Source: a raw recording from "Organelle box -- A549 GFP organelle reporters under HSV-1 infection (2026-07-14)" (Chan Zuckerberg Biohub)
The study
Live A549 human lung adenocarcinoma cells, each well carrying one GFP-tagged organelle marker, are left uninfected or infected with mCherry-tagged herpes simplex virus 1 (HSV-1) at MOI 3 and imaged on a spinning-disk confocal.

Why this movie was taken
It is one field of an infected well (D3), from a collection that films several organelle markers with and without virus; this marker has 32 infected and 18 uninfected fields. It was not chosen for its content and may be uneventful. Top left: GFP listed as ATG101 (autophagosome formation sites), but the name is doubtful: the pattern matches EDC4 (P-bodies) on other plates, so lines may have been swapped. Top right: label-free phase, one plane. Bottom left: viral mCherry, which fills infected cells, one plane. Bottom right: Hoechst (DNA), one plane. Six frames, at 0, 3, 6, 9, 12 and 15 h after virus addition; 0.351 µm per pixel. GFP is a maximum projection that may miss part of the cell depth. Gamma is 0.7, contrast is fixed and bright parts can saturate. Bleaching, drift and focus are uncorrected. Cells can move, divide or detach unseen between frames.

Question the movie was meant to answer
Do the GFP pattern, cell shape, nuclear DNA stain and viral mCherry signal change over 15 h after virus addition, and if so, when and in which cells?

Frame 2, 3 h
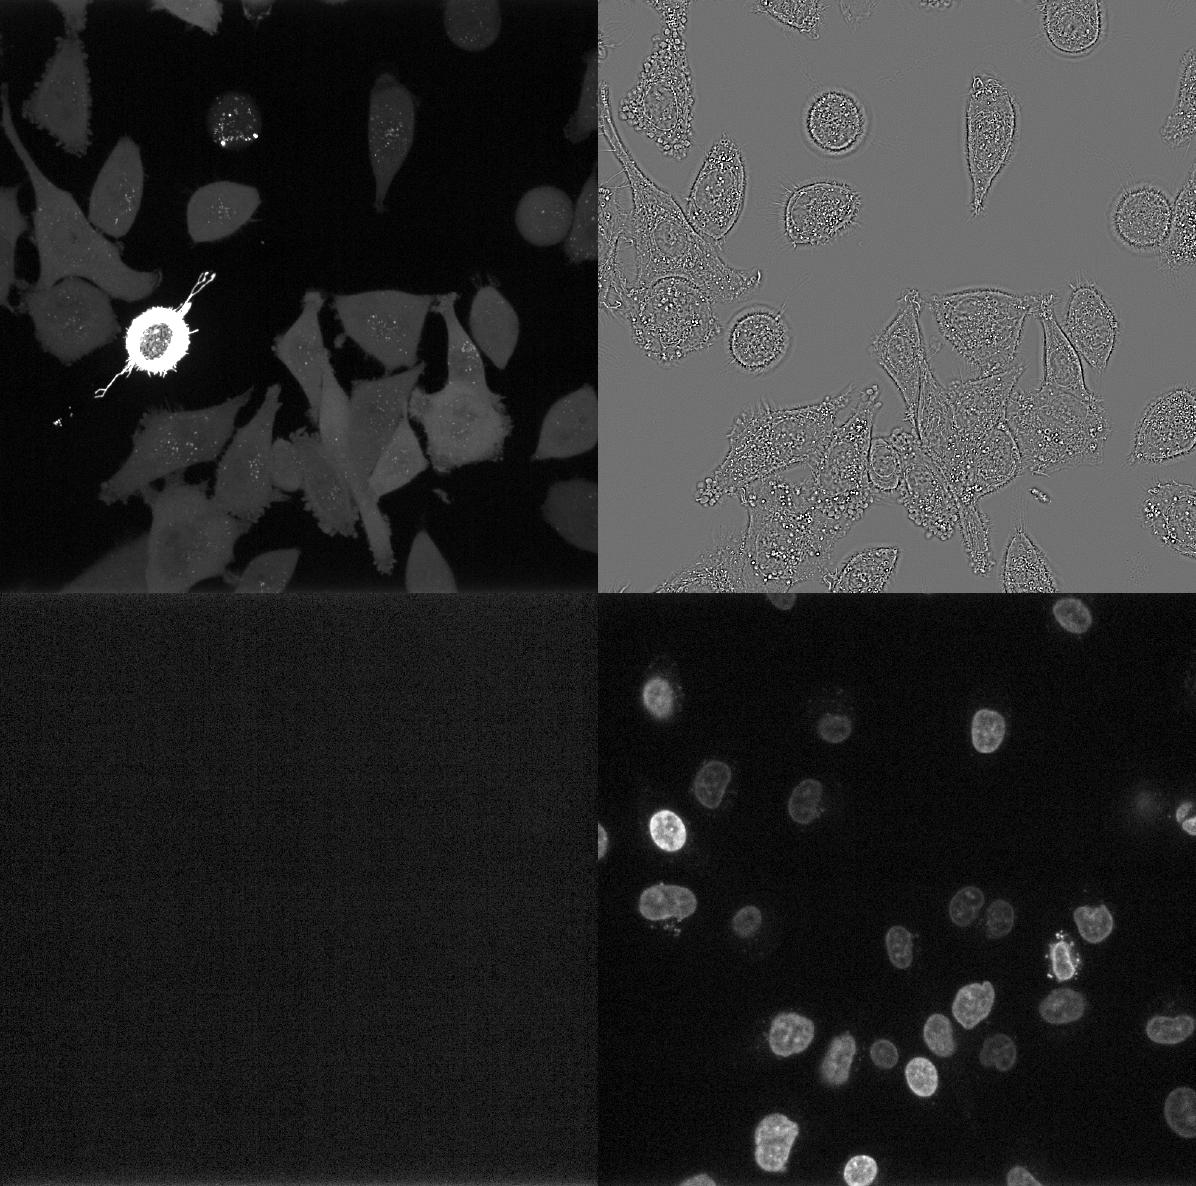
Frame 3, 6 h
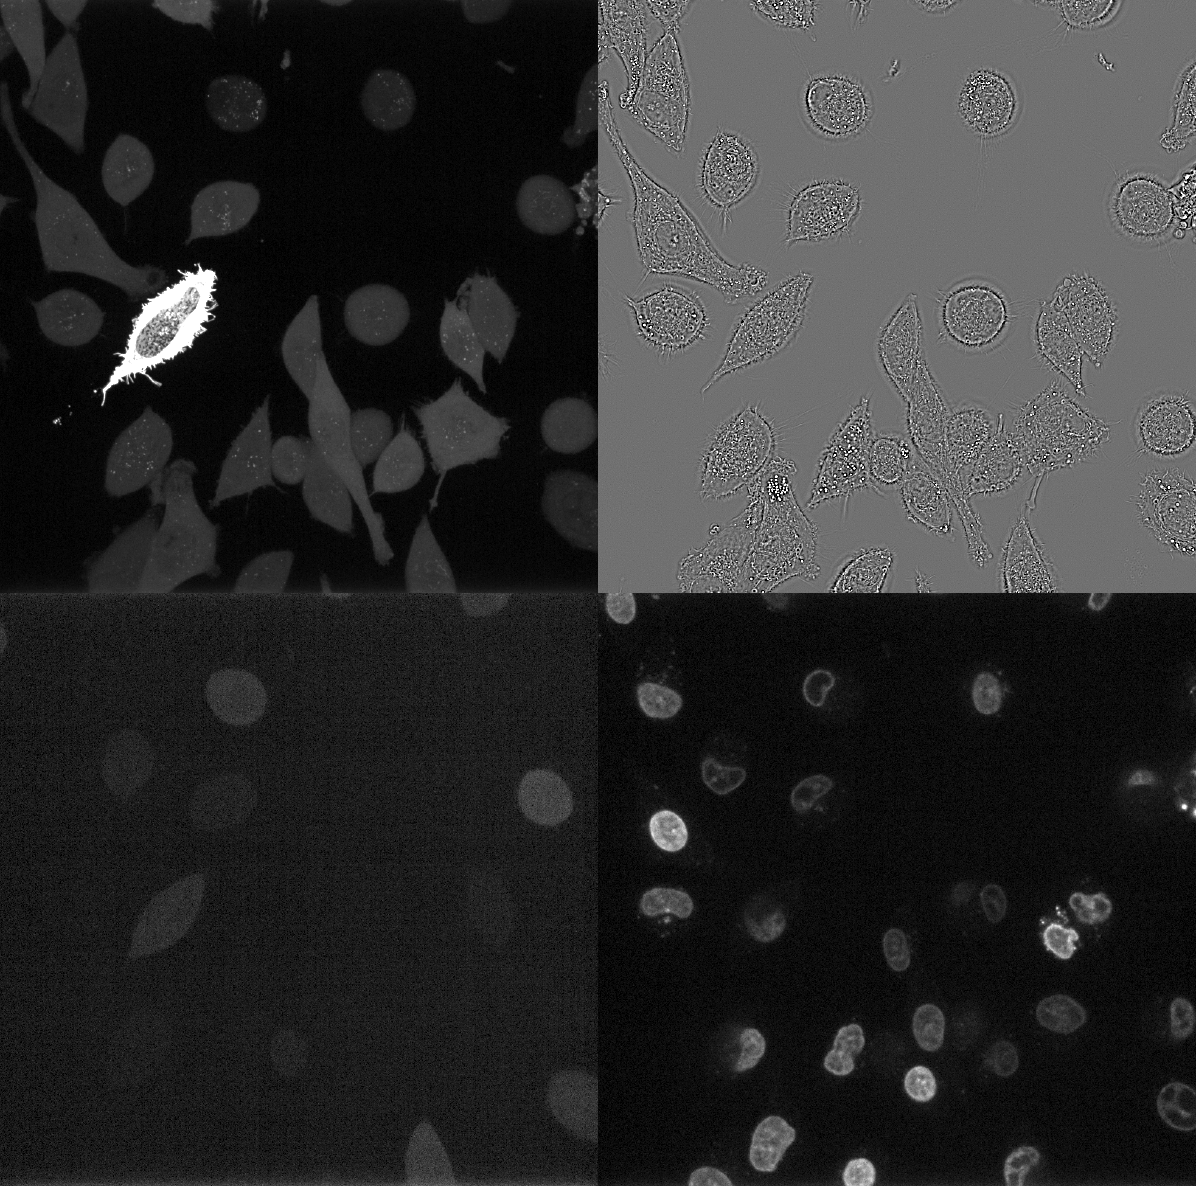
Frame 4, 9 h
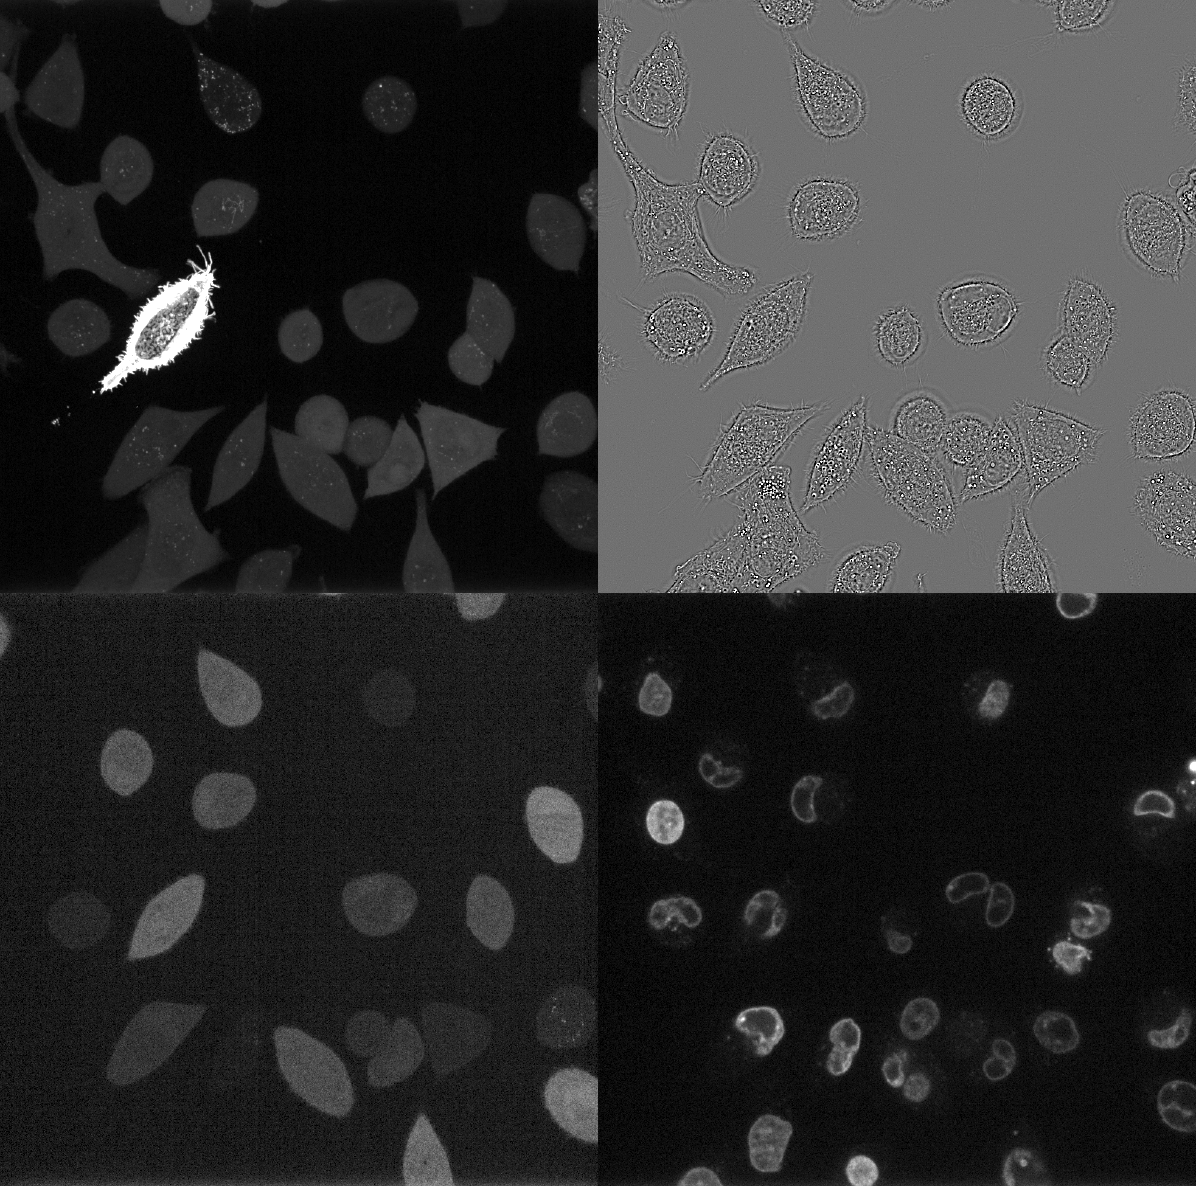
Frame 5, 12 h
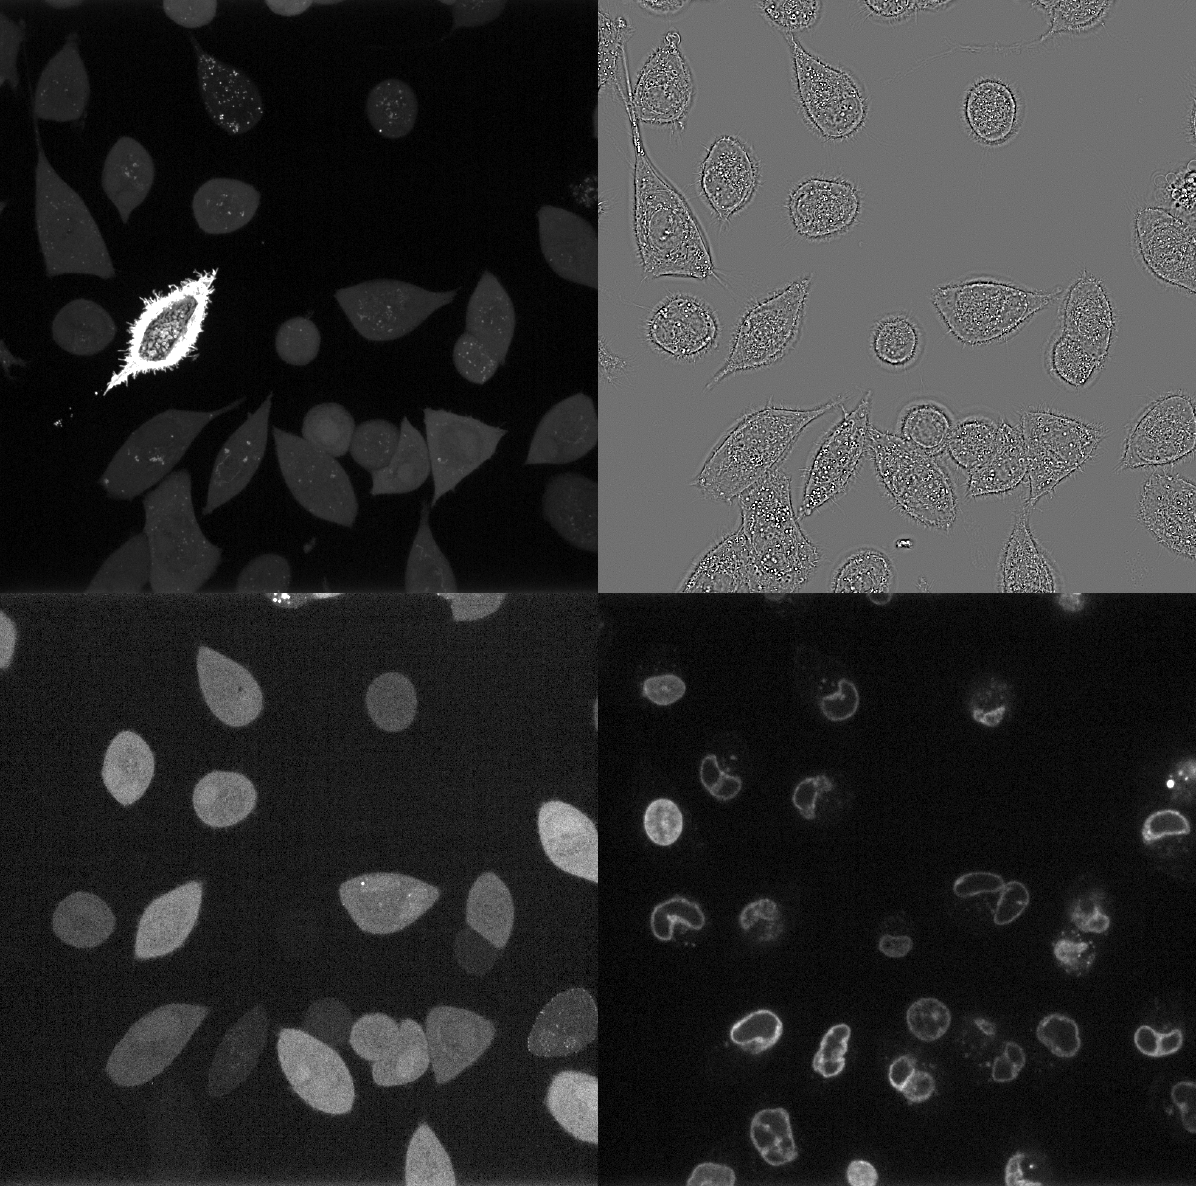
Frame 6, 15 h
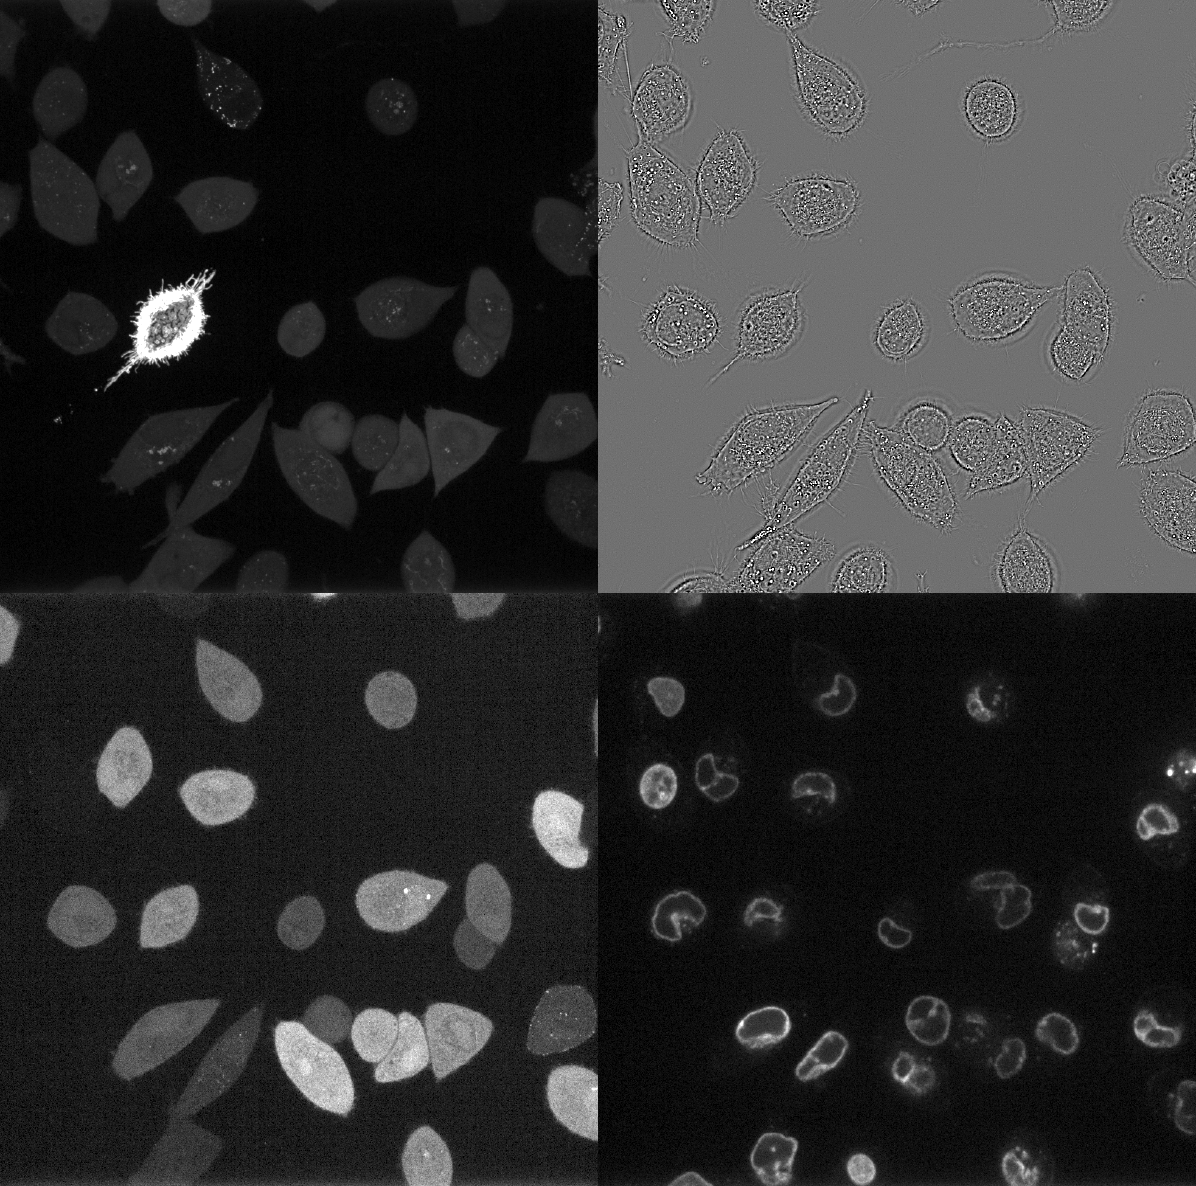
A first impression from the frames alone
A probable merger between a positive and a negative cell precedes hollowing of a bright nucleus, while similar unmerged nuclei stay filled. Seen: at 6 h a small round, faintly mCherry-positive cell touches a negative neighbour. At 9 h one smooth body lies there, with even mCherry, one hollow nucleus and one filled nucleus. The second nucleus is hollow by 12 h. The filled nucleus appears to be one of the brightest, most compact nuclei of 0-6 h. Two other bright nuclei, one upper left and one at the bottom edge, look filled through 15 h. Inference: shared cytoplasm may have carried viral proteins or genomes into a nucleus that would otherwise have been late or spared. Known: HSV-1 can fuse cells, but wild-type strains usually do so little. Alternatives: one cell engulfed the other (entosis), the cells overlap tightly, or the second nucleus was already infected. This is one cell, and nucleus identity across 3 h gaps is not certain.

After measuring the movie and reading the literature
Infected cells fuse with neighbours; nuclei change unequally
In four of four herpes-infected fields, neighbouring lung cells appear to fuse into one cell, and in three two-cell fusions one nucleus looked hollow (infected) before the other, but cells that never fused hollowed on a similar schedule, so fusion is not shown to cause it.

What cannot be shown comes first. The claim that fusion drives the second nucleus to hollow needs infection-matched unfused recipients, short intervals, z-stacks and a fusion block. None exists here. The one comparison that could be run does not support it: 8 of 11 unmerged objects without mCherry at 6 h are hollow by 15 h, 3 of 3 merged recipients are not statistically different, and the unfused cell beside the C_3_4 merger hollows in the same frame. The bright nuclei that stay filled sit in cells with little or no mCherry to 15 h, so they show absent or late infection, not protection by not fusing.

HSV-1 replicates in the nucleus and pushes host DNA to the rim, giving the hollow look (established; openings of PMC5378911 and PMC6832731).

What is seen is merger, in 4 of 4 infected fields from two wells. In the main movie a cell with faint mCherry (17 above background) and a neighbour with about 1 are separated by a GFP gap at 6 h. At 9 h one spindle holds two nuclei with level mCherry (171, 178, 176), while a touching unfused pair shows a step. In C_3_4, GFP 52 and 130 become 73-81 with even mCherry 104-112; an overlapping third cell stays at 3. In D_3_13, GFP 95 and 191 become 130-142. In C_3_1 several cells form one large body with several hollow nuclei. Two uninfected fields show no obvious merger by eye in 7 frames, a weak test without mCherry.

In the 3 two-cell mergers, one nucleus is hollow while the other looks filled, and both are hollow one or two frames later. For the main movie this is less secure: the filled nucleus is smaller, dimmer and softer than before (848 vs 1203 px; 118 vs 310), as a section through the cap of a hollow nucleus would be, and identity rests on position. D_3_13 and C_3_4 do not have that weakness, keeping size and texture.

Import of mCherry from the partner is inference. A filled nucleus in a clearly positive cell is unusual, but about 5 apparently unmerged examples exist among 119. The mCherry evenness is from one plane and is not a projection effect.

HSV-1 fusion is known, mostly from syncytial variants or salubrinal (PMC5962101; review PMC13556964). The strain here is not stated. What remains is modest: pairwise fusion in A549 at MOI 3, by 9 h in D3, can place nuclei at unequal stages in one cytoplasm, which could mislead per-cell timing of mCherry or organelle change.

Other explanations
1) Recipient independently infected; fusion incidental to hollowing. For: MOI 3; 8 of 11 unmerged cells hollow by 15 h; 3 of 3 merged recipients vs 5/11 (clear by 12 h) or 7/11 (partly included) is not different (one-sided Fisher 0.15 and 0.33; small, mixed times); other4's unfused neighbour hollows in the same frame. About 75-80% as the account of hollowing. 2) Apparent filled nucleus is an optical section through the cap of an already hollow one, or identity is swapped. For: smaller, dimmer, softer in the main movie. Against: other3 and other4 keep size and texture. Together about 35% for the main movie; fusion unaffected. 3) Overlap or tight contact. For: crowded island. Against: mCherry is one plane and level; real overlaps show steps. About 5%. 4) Entosis. Against: no vacuole or crescent; intermediate GFP. About 2%. 5) Pre-existing binucleate cell. Against: two cells at 3 and 6 h. About 1%; the upper-centre cell of this movie is such a cell and its nuclei hollow together.

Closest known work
Nearest opened: PMC5962101 (passages): cell fusion rarely occurs in HSV-1 infection; syncytial mutants or salubrinal-treated wild type form syncytia; salubrinal-induced fusion rises with MOI; gBsyn prefers uninfected neighbours. Same: HSV-1 fusion. Differs: the passages read use fixed endpoints in Vero and BHK21, with no following of nuclei. PMC13556964 (passages): review; infected cells fuse directly with adjacent uninfected cells; no nuclear time course. PMC10892784 (opening only): hyperfusogenic gB of strain ANG. PMC5378911, PMC6832731 (openings only): HSV-1 chromatin marginalisation, gradual in the latter; same hollow look, no fusion. Left as new: only the time-lapse detail that nuclei of unequal stage share one cytoplasm before both hollow, 3 pairs. Not found in checks (openly licensed papers, titles and abstracts).

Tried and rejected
Automatic hollowness scores failed on folded, touching or out-of-focus nuclei, so filled/hollow was judged by eye, unblinded, from galleries and discs. My idea that filled nuclei in strongly mCherry-positive cells occur only in merged bodies was dropped: a check shows about 5 apparent exceptions. The spared bright nuclei were rejected as controls (little or no mCherry). The upper-centre binucleate cell was rejected as a merger. A second body in other4 (near 270,350) is unresolved and not counted. At 12 h the mCherry threshold joins neighbours, so areas stop at 9 h. Projection: GFP is a maximum projection and could hide overlap, but mCherry and Hoechst are single planes; mCherry evenness cannot come from projection, while the filled look in the main movie can come from the single plane. Gamma was inverted; Hoechst of the brightest nuclei clips at 0-3 h, mCherry in the merged body does not.

